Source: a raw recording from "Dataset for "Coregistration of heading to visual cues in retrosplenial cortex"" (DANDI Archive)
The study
The authors use two-photon calcium imaging through a cranial window over posterior dysgranular retrosplenial cortex in awake, head-fixed mice inside a round, air-floated chamber with visual cues on its wall. They ask how this cortex relates the sense of heading to visual landmarks. Other recordings image axons arriving in this area, or use other ways of changing heading.

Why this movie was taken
It is one of many recordings in which a motor turns the chamber (wall and floor) around the mouse. It shows the first rotation block, lit according to the protocol, in female mouse SKKS091. Excitatory neurons express GCaMP6s (Slc17a7-Cre transgenic), brighter when calcium rises. One greyscale fluorescence panel, 1.36 µm per pixel, about 650 µm across. The clip lasts 59.6 s (150 frames, 0.4 s apart, each the average of 4 raw frames) and is a short excerpt; timing assumes 10 raw frames/s as in the paper, while the file states about 20. Heading relative to the chamber starts at 185 degrees and advances about 20 degrees/s; full turns end at 18.4, 36.7 and 54.9 s. Cue positions were not recorded. Sideways motion was corrected, focus shifts and bleaching were not; contrast is fixed; the picture may be rotated or mirrored.

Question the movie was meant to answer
Does the activity of individual neurons vary with heading relative to the chamber, and is any such pattern repeated from turn to turn?

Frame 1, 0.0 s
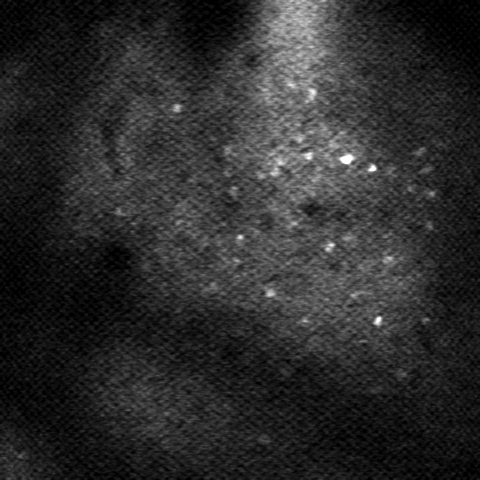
Posterior dysgranular retrosplenial cortex combines visual input with head-direction and self-motion signals, and is thought to help anchor the sense of heading to landmarks. Here its excitatory neurons carry GCaMP6s: spikes open voltage-gated calcium channels, calcium binds the sensor, and the cell body brightens, then fades over roughly a second or more. At 20 degrees/s that lag would smear and delay a response by tens of degrees. Because the chamber turns around a fixed head, passing cues change heading relative to the chamber without the vestibular signal of a real head turn. A neuron tied to a cue should therefore brighten near the same heading on each turn, while one driven by arousal or movement need not.

At 185 degrees, activity looks sparse. Two neighbouring cells and a third farther away stand out strongly, a dozen or so compact spots of roughly soma size are moderately bright, and most cells are lost in a diffuse haze, probably neuropil, the mesh of dendrites and axons. The broad dark bands are probably shadows of overlying blood vessels, so few cells there can be judged. One frame cannot separate a neuron that is firing now from one with constantly high sensor or calcium; only change across the turns can.

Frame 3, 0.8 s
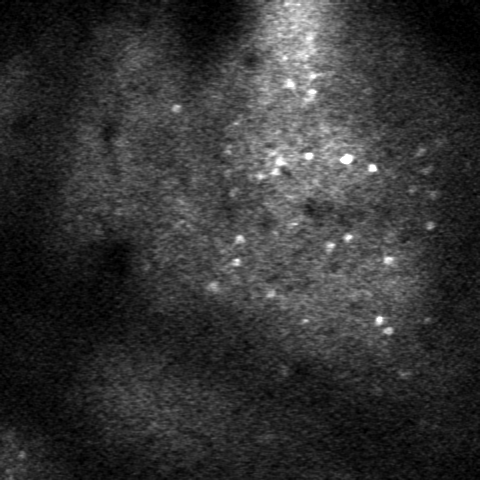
A scattered subset of excitatory neurons has become more active as heading moved from 185 to about 201 degrees, most likely because brief bursts of spikes let calcium in. The rise is staggered: two cells in the bright upper strip and one near the middle of the field brighten by 0.4 s. By 0.8 s they are joined by a small group beside the bright pair, another cell in the lower centre, and a neighbour of the isolated bright cell, which goes from barely visible to strong. Climbing over a few tenths of a second fits GCaMP6s.

The whole field also brightens by about a fifth, vessel shadows included, so small gains should not be read as firing; brain movement or a change in collected light could cause it. The clearest responders at least double, and one lower cell dims, so a common gain cannot explain them.

The responders are intermingled with quiet cells. Shared visual input could recruit them, but so could arousal, movement or, if rotation has just begun, its onset. A heading response should return near 18–19 s; an onset or arousal response need not.

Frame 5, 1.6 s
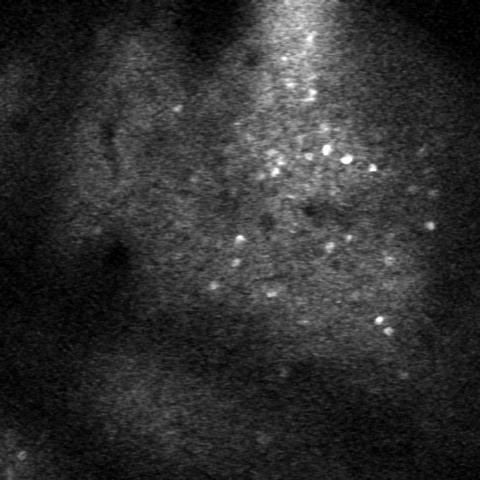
Activity is passing from one subset of excitatory neurons to another as heading moves from about 201 to 216 degrees. The clearest newcomer, beside the bright pair, is indistinct at 0.8 s, strong by 1.2 s and stronger still at 1.6 s, probably after a spike burst. Meanwhile its neighbour on the side away from the pair fades to a faint ring, as expected of a soma whose sensor is largely excluded from the nucleus. Several other cells that were bright at 0.8 s also dim, while one near the edge of the labelled patch brightens.

These opposite changes between neighbours argue against a single arousal or rotation-onset signal shared by all cells. They could reflect different heading preferences, or simply staggered bursts. The fading is quick for GCaMP6s, so a focus shift may contribute, although nearby bright cells persist. If the newcomer is heading-tuned, it should rise again near 19.5–20 s.

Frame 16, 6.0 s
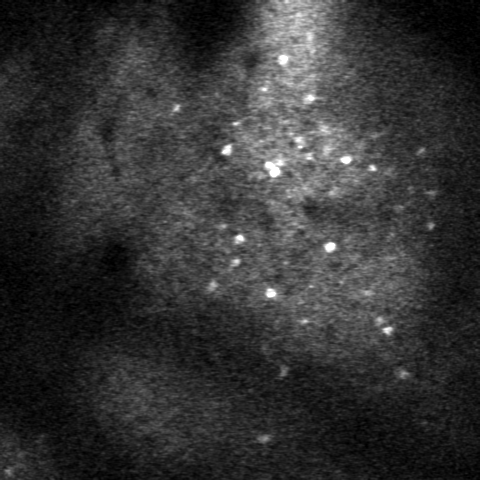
The active set of excitatory neurons keeps changing as heading advances from about 216 to 303 degrees, with two distinct kinds of response. The lower-central cell turns on within one step at 2.0 s (about 223 degrees) and stays strong through 6.0 s, about 80 degrees of rotation, so it probably keeps firing or bursts repeatedly. In the row of three strong cells, the innermost fades into the haze between 3.2 and 4.4 s while its middle neighbour brightens. The once-isolated lower cell also fades, leaving its neighbour brighter.

Between 5.2 and 6.0 s, several separated cells brighten nearly together: one at the edge of the bright patch that was only a faint ring, a lower cell, one in the upper strip, and the touching central pair, which was already active from about 1–3 s. The whole field gains roughly a seventh over the same steps, so the pair's modest gain is weak evidence of new firing, whereas the patch-edge cell more than triples. Shared visual drive near 290–300 degrees could recruit them, but so could movement or arousal. A heading response should recur near 24 s, and the lower-central rise near 20–21 s.

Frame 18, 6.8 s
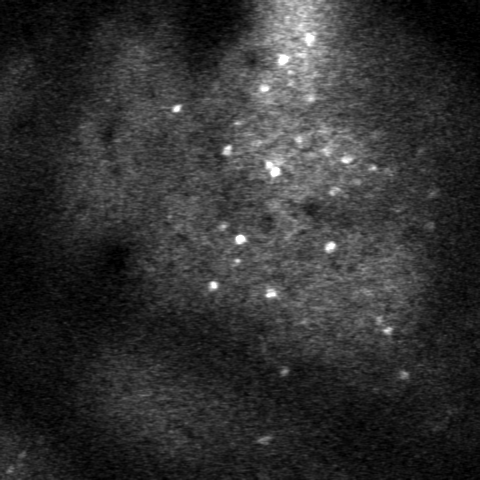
Another handover is under way among the excitatory neurons as heading moves from about 303 to 318 degrees, and the newcomers join at different times. By 6.4 s a lower cell at the edge of the haze goes from faint to bright and its already active neighbour strengthens; both stay bright at 6.8 s. One upper-strip cell climbs across both steps, while another strip cell and an isolated cell beyond the patch rise mainly after 6.4 s. Such steep rises probably follow short spike bursts.

The two touching central cells both stay near saturation, so their relative timing cannot be read here. Another strip cell, several cells along one flank, and the outermost, middle and inner cells of the bright row also dim. The whole field loses several per cent by 6.8 s, which could add to that shared fading but would not explain the strong rises elsewhere. If heading drives the newcomers, they should return near 24.8–25.2 s.

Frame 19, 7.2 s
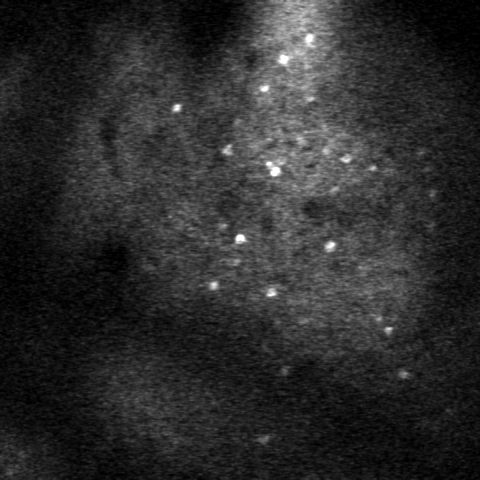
Most of the dimming in this step should not be read as neurons falling silent, because the whole field loses light together as heading moves from about 318 to 326 degrees. The labelled patch, the weakly labelled surroundings and the vessel shadows all dim by roughly a tenth within 0.4 s, adding to a decline that began after 6.0–6.4 s. A slight shift in depth or other brain movement could do this. No abrupt change in tissue structure confirms a new plane, although a dark, probably vascular strip outside the patch looks longer. A movement by the mouse could be responsible, but the animal is not visible.

The larger touching cell, the lower-central cell and the two brightest strip cells stay strong, though saturation could hide modest losses. A few cells lose clearly more than the field, including the small cell below the bright row and the one below the outer lower-central cell, so some calcium clearance is possible. No clear newcomer offsets the losses. The same field-wide decline probably contributed to the shared fading along one flank at 6.8 s.

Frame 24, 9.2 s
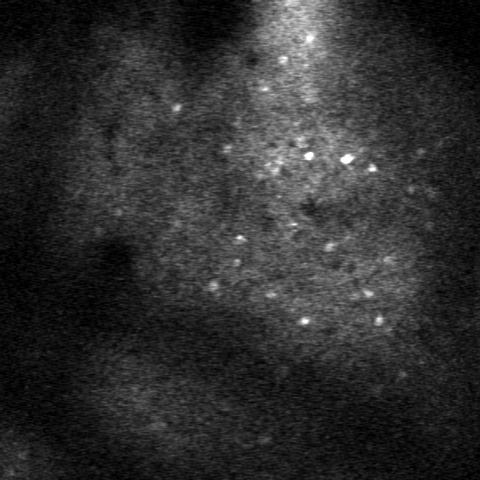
A row of three excitatory neurons recovers while other cells fall away as heading moves from about 326 degrees, through 360, to about 6. On one side of the central cluster, the row's middle cell strengthens by 7.6 s and saturates by 8.0 s, the outer one climbs through 8.4 s, and the inner one returns from the haze by 7.6–8.0 s. All three were bright near 5.6 s and faded together by 7.2 s, so they are returning rather than newly recruited. Resumed spiking is likely, but their common dip may partly reflect movement of the imaged plane.

Meanwhile, the larger touching cell declines after 7.6 s and sinks into the haze by 9.2 s. The lower-central cell falls over about two seconds, as expected if firing has eased and GCaMP6s is clearing, which makes its response very broad in heading. Several upper-strip cells weaken too.

The clearest newcomers lie at the lower edge. One brightens by 8.4 s, dips and is saturated by 9.2 s, and two others are clear only by 9.2 s. If heading drives them, the first should rise again near 26–27 s and the later pair near 27.5 s.

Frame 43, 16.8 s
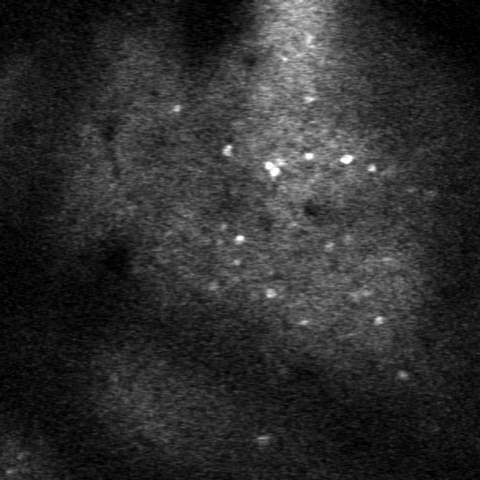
The touching central pair of excitatory neurons becomes active again as heading moves from about 6 to 155 degrees. Its larger cell is strong by 14.4 s (near 107 degrees). Its partner, barely distinct then, saturates by 15.6 s, while the flank cell climbs from faint to bright. All three stay bright at 16.8 s, suggesting repeated spiking with staggered onsets. These occupy the same positions as the pair and patch-edge cell that brightened at 5.2–6.0 s, so they have responded together again about half a turn later, before that heading recurred. That weakens the case for a single preferred heading: they might prefer two opposite headings, as bidirectional cells in rat dysgranular retrosplenial cortex do [PMC6055052], or follow arousal or movement.

The middle cell of the trio stays near saturation throughout, so it is broadly active or constantly bright, and a rise near 26 s would be a poor test of its tuning. Elsewhere, one lower-edge cell stays strong until about 14.4 s and then eases, a small lower cell flashes near 12 s, and the upper-strip cells from 9.2 s fade. No full turn has finished, so same-heading repetition remains untested.

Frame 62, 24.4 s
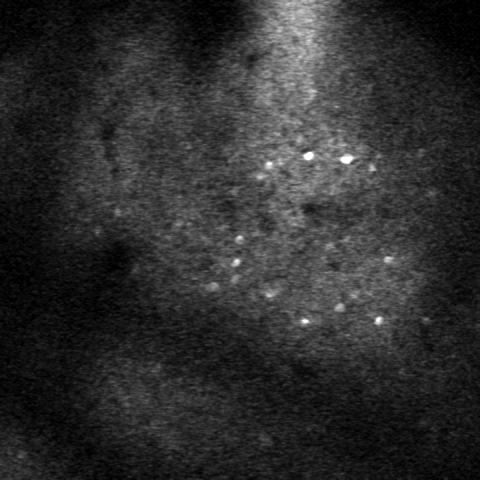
The first full turn is over, and the excitatory neurons do not simply replay it as heading moves from about 155 degrees through a second start to about 304. The touching pair and flank cell fade over several seconds, mostly by 20.8 s, probably as firing eases and GCaMP6s clears. Only the smaller of the pair is moderately bright again at 24.4 s, so their joint response at 290–300 degrees has not clearly recurred.

The trio's inner cell has been strong almost continuously since 8.0 s, apart from a brief dip near 18.4 s, and is saturated at 24.4 s, headings at which it was in the haze last turn. That argues against a fixed heading response and suggests another drive, such as arousal or movement.

Lower down, two cells at the haze's edges strengthen by 22.0 s and the spot below the lower-central cell by 23.2 s. At 23.2–24.0 s (about 280–296 degrees) a small lower cell more than triples and another appears from nothing, probably after spike bursts; neither was at its peak at that heading last turn. The lower-central cell shows no sustained new rise and is weaker by 24.4 s.

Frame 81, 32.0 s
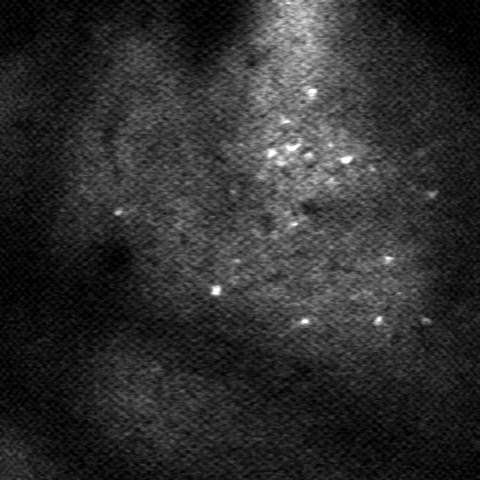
The second turn brings new cells rather than a replay of the first as heading moves from about 304 through 360 to about 93 degrees. A small elongated cell below the central cluster switches on at 26.8–27.2 s (about 357 degrees) and stays bright through 32.0 s, and the innermost cluster cell brightens with it; both were weak at these headings last turn. In the trio, the outer cell is strong by 28.0 s, near 14 degrees, and weak by 30.8 s, while the inner cell dips at 27.2 s, recovers at 28.0 s and fades again. Both were also strong near 6 degrees last turn, but the inner cell's high level near 304 degrees remains unmatched. An upper-strip cell is bright from about 25.6 s, too sustained to mark a narrow heading range.

Between 30.8 and 32.0 s, several cells inward of the trio and a lower cell at the haze's edge brighten steeply, probably through near-synchronous bursts. They are not the touching pair active near 107 degrees last turn, which stays in the haze, and this lower cell was silent then. Shared arousal, movement or visual drive remains possible. Three lower cells stay bright throughout, showing little heading dependence here.

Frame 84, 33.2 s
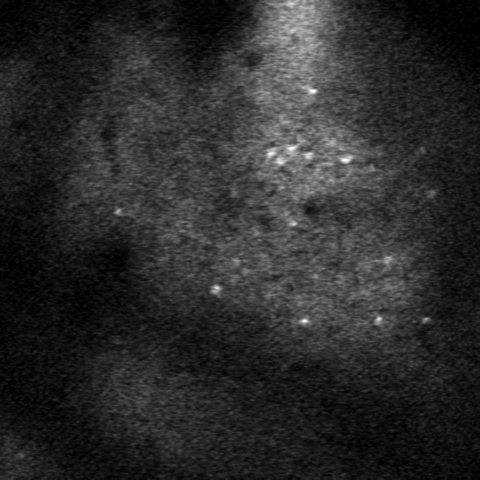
The near-synchronous burst that peaked around 32.0 s is subsiding as heading moves from about 93 to 116 degrees, probably because firing has eased and calcium is being cleared. The lower cell at the haze's edge falls step by step from saturation to little more than half, the small upper-strip cell sinks into the haze by 32.8–33.2 s, and a cell on the far flank fades to a faint patch. Two smaller central cells instead hold or strengthen slightly at 32.4 s before easing, and two cells along the lower edge lose less.

The whole field, vessel shadows included, also loses up to about a tenth of its light, so small losses need not mean reduced firing; slight brain movement could cause this. The steep falls of the lower and upper-strip cells are far larger than that.

The cells in this burst are different from the touching pair and flank cell that were bright from about 107 to 155 degrees last turn, and those remain dark now. So this is not a second match at this heading. A shared drive such as arousal or movement fits the joint rise at least as well as heading.

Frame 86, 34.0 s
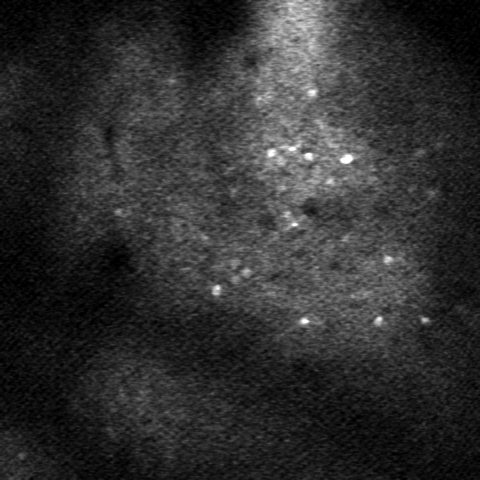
Some central excitatory neurons are becoming active again as heading moves from about 116 to 132 degrees, probably through renewed spiking. The outermost cell of the bright cluster climbs in both steps and ends saturated and fuller in outline. An inner neighbour stays modest until 33.6 s, then becomes strong, and a small cell just below them emerges only at 34.0 s. Over that same step, a cell on the opposite flank of the cluster sinks into the haze while the cell beside it stays strong, so the neurons do not share one gain change.

The field as a whole also regains about a tenth of its light: the cell at the haze's edge dips at 33.6 s and recovers, and a faint group beside it appears. Some of the decline I described at 33.2 s was therefore probably not reduced firing.

The touching pair and flank cell that were bright near 131 degrees last turn stay dark, so that response has not recurred. The outermost and inner cells were bright then too, but had been so for many seconds. If this new rise is heading-tied, it should recur near 52 s.

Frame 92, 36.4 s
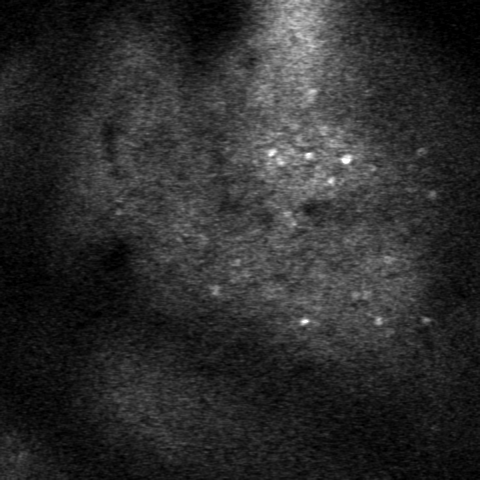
The excitatory population is mostly quieting as heading moves from about 132 to 179 degrees, just before the second turn ends, and its cells fall out at different times. The small elongated cell below the central cluster drops to half strength by about 35.2 s (near 155 degrees), ending a response that began near 357, and the upper-strip cell sinks largely into the haze by 35.2 s. The cluster's middle cell holds until 35.2 s, then weakens, while the lower cells at either edge of the haze decline over about two seconds. This spread fits firing easing at different moments while GCaMP6s clears. A slight focus shift may contribute: thin processes appear beside two cells at 34.4 s, then vanish.

The cluster's outermost cell stays bright and the small cell below it persists, so their rises near 132 degrees are not brief, narrow responses. One inner cell also emerges modestly from 34.8 s. Central activity also faded late last turn, but in other cells and mainly after 155 degrees, so this does not repeat it.

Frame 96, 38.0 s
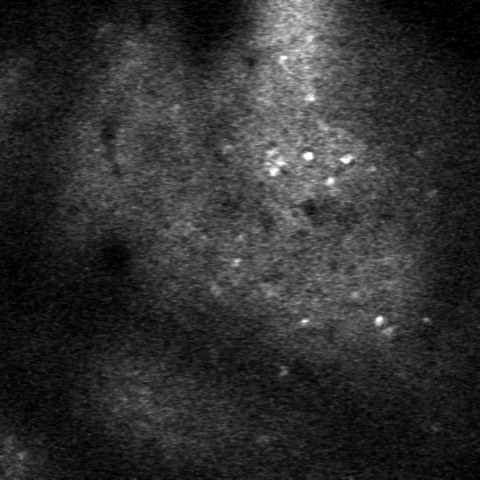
Several excitatory neurons become active again, probably through new spike bursts, as heading moves from about 179 to 210 degrees and the third turn begins. The cluster's middle cell, which had just weakened, recovers by 36.8 s and saturates by 37.2 s. A lower cell at the haze's edge climbs over the same period and stays saturated; the cell touching it emerges only by 37.6–38.0 s. At 38.0 s the larger cell of the touching central pair, dark for most of the second turn, doubles within one step and an inner neighbour strengthens with it. Meanwhile the cluster's innermost cell fades progressively, and the isolated lower cell also weakens, so this is not one shared gain change.

A thin process, perhaps a dendrite, appears at 38.0 s beside an upper-strip cell, so a slight focus shift may contribute to that cell's brightening.

The larger pair cell, its inner neighbour and the small touching lower cell also brightened near 200–216 degrees on the first turn. On the second turn they did not: the pair cell was fading from earlier activity. Turning is already under way now, so rotation onset cannot explain these rises, but shared arousal or movement remains possible.

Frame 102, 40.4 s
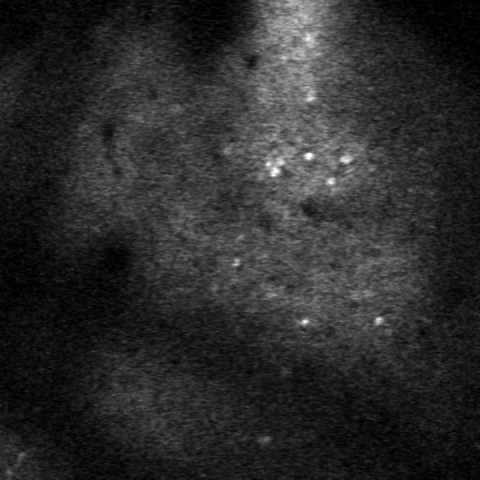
The excitatory neurons recruited at the start of the third turn now separate into brief and sustained responders as heading moves from about 210 to 258 degrees. The larger cell of the touching central pair and the cluster's middle cell stay strong, probably through continued spiking, so neither marks a narrow heading range here. The innermost cluster cell loses its remaining signal over about two seconds, as expected if firing has stopped and GCaMP6s is clearing. The small cell touching the bright lower cell is largely lost by 38.8 s, and the isolated lower cell stays faint. The bright lower cell itself fluctuates rather than declining steadily, recovering at 39.2 s and dimming again by 40.4 s. The smaller partner of the central pair becomes clearer only at 40.4 s.

Focus limits one reading: the upper-strip cell that had a thin process at 38.0 s weakens by half within one step after 38.4 s, so its brightening is poor evidence of a burst. A lower-edge cell dips at 38.4–38.8 s and returns at 39.2 s, near 234 degrees. It is not the lower-central cell that rose near 223 degrees on the first turn; that cell stays faint now, so its response has not recurred.

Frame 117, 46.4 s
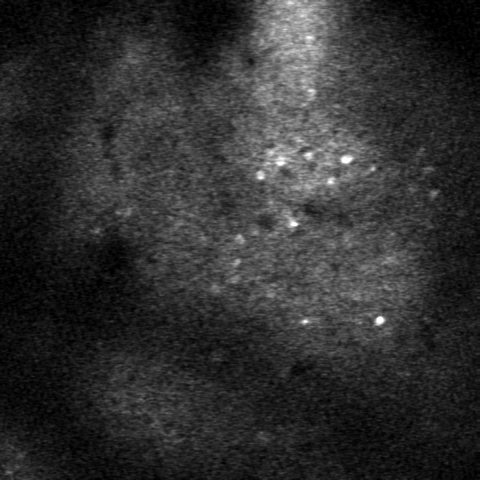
Different excitatory neurons in the central cluster take over as heading moves from about 258 degrees, through 360, to 16, probably as spiking eases in some and resumes in others. The outermost cell strengthens by 41.6 s, eases near 43 s and saturates by 44.8 s. By 42.0 s (about 293 degrees) the cell below it gains a touching neighbour, which fades by 43.2 s while the larger partner strengthens to 44.4 s (about 339 degrees) and then eases. This is not the touching pair of the first turn, which lies on the other side of the cluster. The small neighbour itself did brighten near 303–318 degrees then, a modest match.

The first-turn pair's larger cell stays strong until 43.2 s and is lost by 44.4 s, giving one long response over about 210–320 degrees that the second turn lacked. The middle cell fades with it, then partly returns.

The small elongated cell below the cluster switches on at 44.4–44.8 s (about 339–347 degrees). It switched on near 357 degrees last turn, which makes this the best repeat so far. Two others on the inner side strengthen by 46.4 s. A lower cell stays saturated from 42.0 s, too broad a response to mark one heading.

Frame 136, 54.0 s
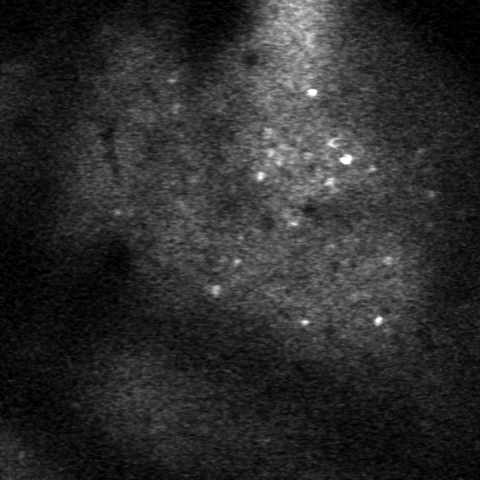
The third turn now gives the clearest, though still unproven, repeat in the excitatory population as heading moves from about 16 to 165 degrees. The small elongated cell below the central cluster stays bright until about 53.6 s and begins to ease by 54.0 s. It has therefore been active from about 339 to 165 degrees, close to its 357 to 155 on the second turn; on the first it was only faintly raised over these headings. A lower cell at the haze's edge peaks at 48.0 s (about 50 degrees) and again at 49.6–50.4 s (about 83–98 degrees), then weakens. The same cell peaked at 85–100 degrees on the second turn but was silent on the first. The cluster's outermost cell becomes fuller and saturated between 51.6 and 52.8 s, as predicted for 52 s, although it was already bright at other headings.

The upper-strip cell goes from faint to saturated by 47.6 s and eases only after 53 s, a response spanning over 100 degrees. Its small neighbour and a cell beyond the patch brighten together around 50.4–51.6 s, so shared arousal or movement remains possible. Inner cluster cells fade at different times. A ring-like cell appearing at 54.0 s could reflect calcium or focus.

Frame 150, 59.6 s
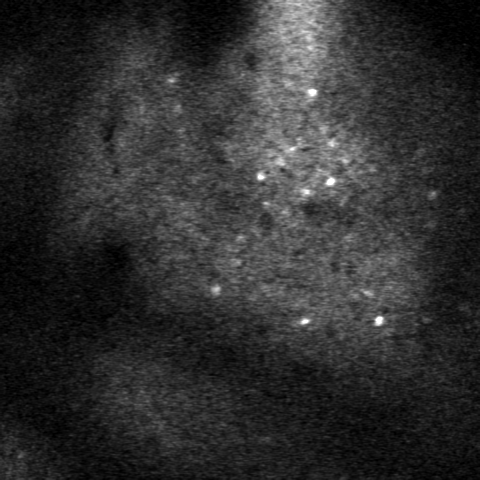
The fourth turn begins with another handover among the excitatory neurons as heading moves from about 165 to 277 degrees, probably as spiking ends in some and resumes in others. The small elongated cell below the cluster fades into the haze by 55.6 s (about 200 degrees). The cluster's outermost cell drops after 55.2 s and is faint by 58.8 s. Its ring-like neighbour strengthens by 54.8 s and stays mostly bright through 56.8 s, which favours calcium over focus for its appearance. Two close inner cells are bright by 55.6–56.8 s (200–222 degrees); one fades by 58.0 s and the other about a second later.

Only one of these was among the inner cells that rose near 210 degrees on the third turn. The stronger of those, the larger cell of the touching pair, stays dark now, so its response at this heading appeared on the first and third turns but not on the second or fourth. The upper-strip cell eases by 57.6 s and is bright again by 58.0 s, unlike its earlier timing. A cluster-wide dip near 58.4–58.8 s may include focus, but the lower cluster cell's saturation at 59.6 s probably reflects a burst.

Activity clearly varies during rotation, yet repetition is partial; these turns cannot separate heading from arousal or movement.

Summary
Posterior dysgranular retrosplenial cortex is thought to combine visual landmarks with head-direction and self-motion signals. Here, spiking lets calcium into excitatory neurons, GCaMP6s brightens, and clearance dims it over about a second or more, so responses lag and smear across headings.

Activity stayed sparse and kept passing between intermingled neurons. At 0.0 s a few cells dominated. By 6.8 s a largely different set was active, including lower-central and upper-strip cells, and a touching central pair returned at 14.4–16.8 s. The second turn brought a near-synchronous rise around 32.0 s in other cells, probably a shared burst. Central and lower cells brightened again as the third turn began (36.8–38.0 s), and handovers continued to 59.6 s. Some neurons stayed bright across wide heading ranges.

Neighbours often changed in opposite directions, which argues against one common drive. The whole field, vessel shadows included, also changed by about 10–20% at times (rising by 0.8 s, falling by 7.2 s), probably through brain movement or collected light, so small shared changes are not evidence of firing.

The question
The movie answers partly. Individual neurons clearly vary during rotation (0.0 against 6.8 s, 32.0 against 38.0 s), but repetition by heading is not established. The best candidate is a small elongated cell below the central cluster, active from about 357 to 155 degrees on the second turn (27.2–35.2 s) and 339 to 190 on the third (44.4–55.2 s), but only faintly raised on the first. A lower cell at the haze's edge peaked near 85–100 degrees at 32.0 and 50.0 s, but was silent on the first turn.

Against repetition, the lower-central cell, strong from about 223 to 335 degrees on the first turn, was about half as bright at those headings on the second and weaker still on the third. The larger touching cell responded near 210 degrees at 0.8 and 38.0 s but not afresh on the second or fourth turns. Across roughly 70 cells, turns were no more alike at matching headings than when deliberately misaligned, allowing for chance. Three turns, movement of the imaged plane and unmeasured arousal leave heading unproven.

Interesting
1. The active set drifted over the minute: of 47 clearly active cells, 14 lost over half their signal between the first and last 20 s and 5 more than doubled, while the haze changed by only about 3%, so bleaching is an unlikely cause. Responses could adapt as rotation becomes familiar, or behavioural state could drift, which accounts for much apparent drift in mouse visual cortex [PMC9481246]. Moderate confidence in the change, low in its cause, because the background texture also changed slowly and depth may have drifted. Test with focus-corrected imaging over many turns, with pauses to see whether the cells recover.

2. A touching central pair was active near 285–335 degrees and again at about 107–200 on the first turn. Cells with two opposite preferred headings, described in rat dysgranular retrosplenial cortex [PMC6055052], could do this. Low confidence: the second turn lacked a joint response, and on the third the larger cell was active over 210–320 degrees only. Test with tracked cells, and with symmetric versus asymmetric cues.

3. Separated neurons rose together near 32.0 s, then faded at different rates. A brief shared input, such as arousal, movement or vision, might recruit cells whose own firing then diverges. Moderate confidence in the joint rise, low in its cause; only the lower cell clearly peaked again at this heading on the third turn. Test with pupil, face and body tracking, and by repeating the rotation in darkness.

